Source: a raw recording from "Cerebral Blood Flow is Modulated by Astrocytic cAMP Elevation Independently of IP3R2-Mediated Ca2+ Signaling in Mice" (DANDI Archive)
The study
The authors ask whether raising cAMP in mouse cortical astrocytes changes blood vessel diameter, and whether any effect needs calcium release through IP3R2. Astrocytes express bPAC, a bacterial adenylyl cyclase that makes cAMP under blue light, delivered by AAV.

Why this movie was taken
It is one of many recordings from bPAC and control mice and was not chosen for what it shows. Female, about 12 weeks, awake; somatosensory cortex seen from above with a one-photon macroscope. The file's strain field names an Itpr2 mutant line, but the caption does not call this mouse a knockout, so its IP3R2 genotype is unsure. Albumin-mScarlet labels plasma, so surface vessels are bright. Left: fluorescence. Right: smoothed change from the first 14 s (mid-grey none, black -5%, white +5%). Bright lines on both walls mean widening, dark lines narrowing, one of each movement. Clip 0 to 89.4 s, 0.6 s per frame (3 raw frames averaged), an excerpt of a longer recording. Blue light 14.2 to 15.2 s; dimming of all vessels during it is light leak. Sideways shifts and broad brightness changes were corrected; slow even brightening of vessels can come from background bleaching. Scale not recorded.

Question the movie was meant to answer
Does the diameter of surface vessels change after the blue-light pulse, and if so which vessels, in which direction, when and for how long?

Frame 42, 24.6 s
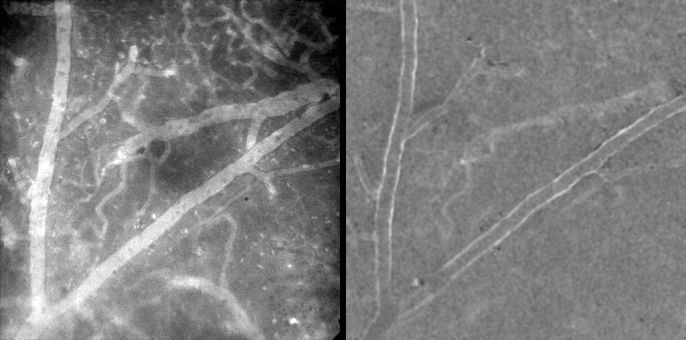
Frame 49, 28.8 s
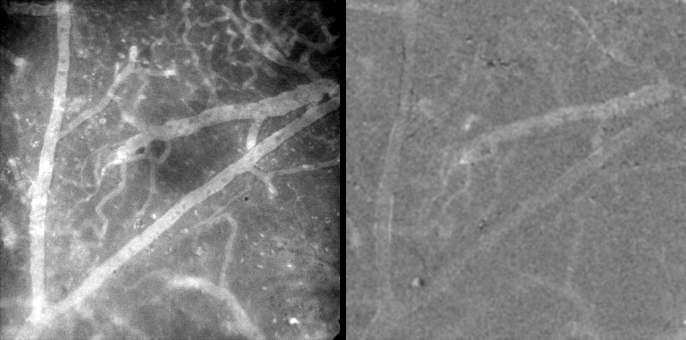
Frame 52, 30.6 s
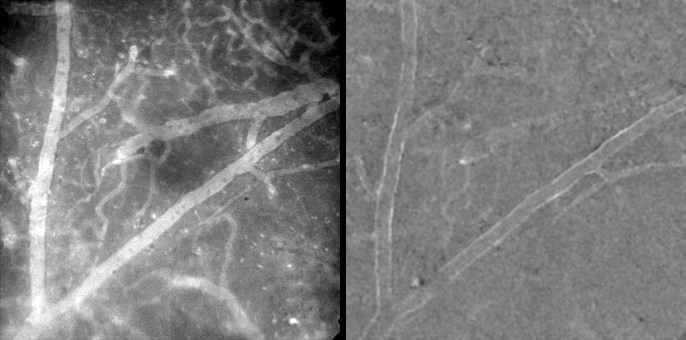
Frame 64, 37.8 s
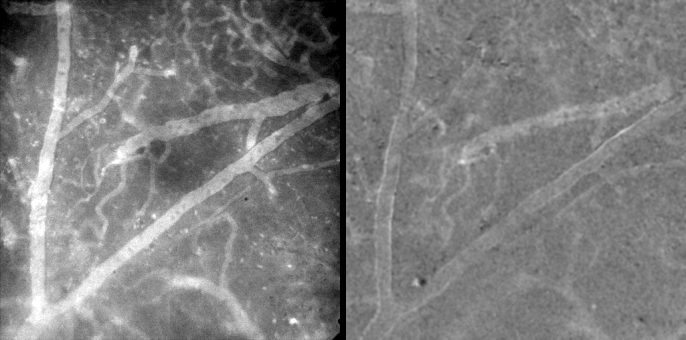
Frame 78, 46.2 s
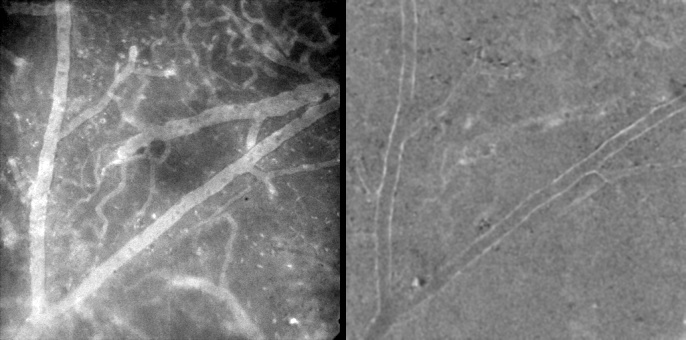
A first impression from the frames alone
Venous brightening might report blood oxygenation rather than plasma content. Seen: the vein brightens across its lumen without clear wall pairs, trailing arteriolar dilations by about 1 s, and from about 35 s it stays brighter than its pre-pulse level in most displayed frames. The notes explain this by more labelled plasma. Established: haemoglobin absorbs in the band where red proteins such as mScarlet emit, and at red wavelengths deoxyhaemoglobin absorbs more than oxyhaemoglobin. Hyperaemia raises venous oxygenation. Inference: less absorption as venous blood becomes more oxygenated could brighten the vein with neither widening nor more plasma, while arterioles, already nearly saturated, would change little. The excitation and emission bands are not given, so the size and even the sign are uncertain.

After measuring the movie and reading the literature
Brain vein brightens just after arteries widen
In two recordings from one awake mouse, a surface vein glowed slightly brighter about one second after most widenings of a nearby artery without clearly widening itself, but a one-colour recording cannot say whether oxygen, red-cell content, vein depth or focus caused it, and a control mouse showed a hint of the same.

The tests that would decide the cause, a second wavelength or an oxygen challenge, cannot be run on this recording. What follows separates what is seen from what is guessed.

Seen: surface arterioles in this awake mouse swing widely, and the vein between them brightens instead. Its lumen averages +0.5% in frames 39-90 and about +0.8% later, while its width stays within noise. It was above trend 0.6-1.2 s after 13 of 15 dilation peaks, and its fluctuations follow arteriolar widening by about 1.2 s (r=0.64, chance limit 0.27). The same mouse's second field repeats this (17 and 16 of 18 peaks). The coupling was present before the pulse, so it accompanies spontaneous dilation and is not evidence of an astrocyte effect.

Against a broad claim: about half of the late rise is shared with arterioles, tributaries are uneven, and probable veins of two other bPAC mice and a control fail the correlation test. For two of these three movies an effect as large as this would usually have been detected (power at least 0.86). Yet the control vein was above trend after 8 of 11 peaks, so neither presence nor absence there is clean. The finding rests on one animal.

Could it be oxygenation? Excitation was 560 nm; the related earlier study collected 630/75. If so, better-oxygenated blood should look brighter: I estimate 2.7-6.5% more vessel light per ten saturation points from recalled spectra, little of it in arteries. Sign and delay fit. But a one-point haematocrit fall would give 4.1%, and the observed change is 8-13% of vessel contrast, a large demand on saturation unless contrast understates vessel light.

Geometry is an equally strong rival. The brightening is lopsided, with opposite correlation on one flank, and removing the vein's apparent shift cuts the link from 0.64 to 0.35. Light integrated across the vein still gives 0.66, so pure sideways movement does not explain it; thickening in depth, which a view from above cannot show, might. Sharpness also follows dilation. Frame averaging and smoothing do not explain a vein-selective delay; the background correction could contribute to the slow rise.

I give oxygenation about 30% as main cause. That haemoglobin alters widefield fluorescence is established (PMC11177117); using pial-vein plasma label as the readout was not found in ten searches of open papers, and the source article could not be opened. The practical lesson is caution: such brightness should not be read as plasma volume or oxygen without a second colour.

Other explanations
1. Vein thickening in depth, shape change, local displacement or refocus (about 30%). For: asymmetric hump, r=-0.56 on one flank; apparent shift r=0.61 with dilation at 1.2 s; sharpness follows dilation; link drops to 0.35 without apparent shift. Against: FWHM flat; signal integrated over ±12 px keeps r=0.66, so not pure sideways shift; surrounding tissue hardly moves; asymmetric brightening could mimic shift.
2. Red-cell/plasma fraction or flow-dependent red-cell arrangement (about 25%). For: high optical sensitivity, transit-like delay. Against: red-cell conservation argues against a sustained haematocrit fall (established principle).
3. Bleaching or the broad correction (about 10% for the fast signal, about 70% for the shared slow rise). For: arterioles, and control vessels (+0.2 to +0.4%), brighten slowly; backgrounds fall 0.1-0.2%. Against: adjacent strips at ±16-20 px do not rise or correlate positively at 1.2 s.
4. Blue-light leak or bPAC-specific effect (below 5% for the coupling): coupling precedes the pulse; a control hint exists.

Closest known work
Nearest opened: PMC11177117 (passages). Same: haemoglobin changes modulate widefield fluorescence through excitation and emission absorption, estimated from oxy/deoxyhaemoglobin and corrected. Differs: tissue neural indicators, correction described for green fluorescence, not venous plasma label. Left as possibly new: only the use of pial-vein plasma-label brightness as the readout, unproven here.
PMC10487464 (opened): related Alb-mScarlet macroscope study, thinned skull, awake; arterioles widened after LED in controls too. No venous brightness in the passages read.
PMC9606131 (opened): liver-secreted plasma labels; artery and vein widths, two-photon.
PMC11931294 (opened): awake HbO/HbR/HbT in arteries and veins by reflectance, not fluorescence.
PMC12698288 (opened, word search only, no match).

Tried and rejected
Could processing make it? Three-frame averaging (0.6 s) blurs the lag, so 1.2 s is known only to about one frame; averaging cannot create a vein-selective delay. Right-panel smoothing is not the source: the unsmoothed left panel gives r=0.63 at 1.2 s. Broad correction could add to the slow rise but would affect arterioles and adjacent strips too. The view from above hides thickening in depth, so projection could produce it. The excerpt gives only 14 s of baseline (23 frames), which weakens statements about a lasting rise.
Rejected: rigid motion, global light, vein widening in the image plane, saturation (0.2% of pixels).
A cruder before/after test at each peak was also positive in 13/16 main, 16/18 and 17/18 second field, but also 11/13 in 366 and 10/12 in control (mean +0.30%, above the main +0.27%); 7/16 in 376. There the vein mainly dips as the artery widens, then rebounds, so this test is not specific and counts against selectivity.
Gain and widening fits are partly collinear, so brightness and FWHM were relied on. Spectra and emission weights were recalled, not fetched. Literature index: openly licensed papers only, ten searches.

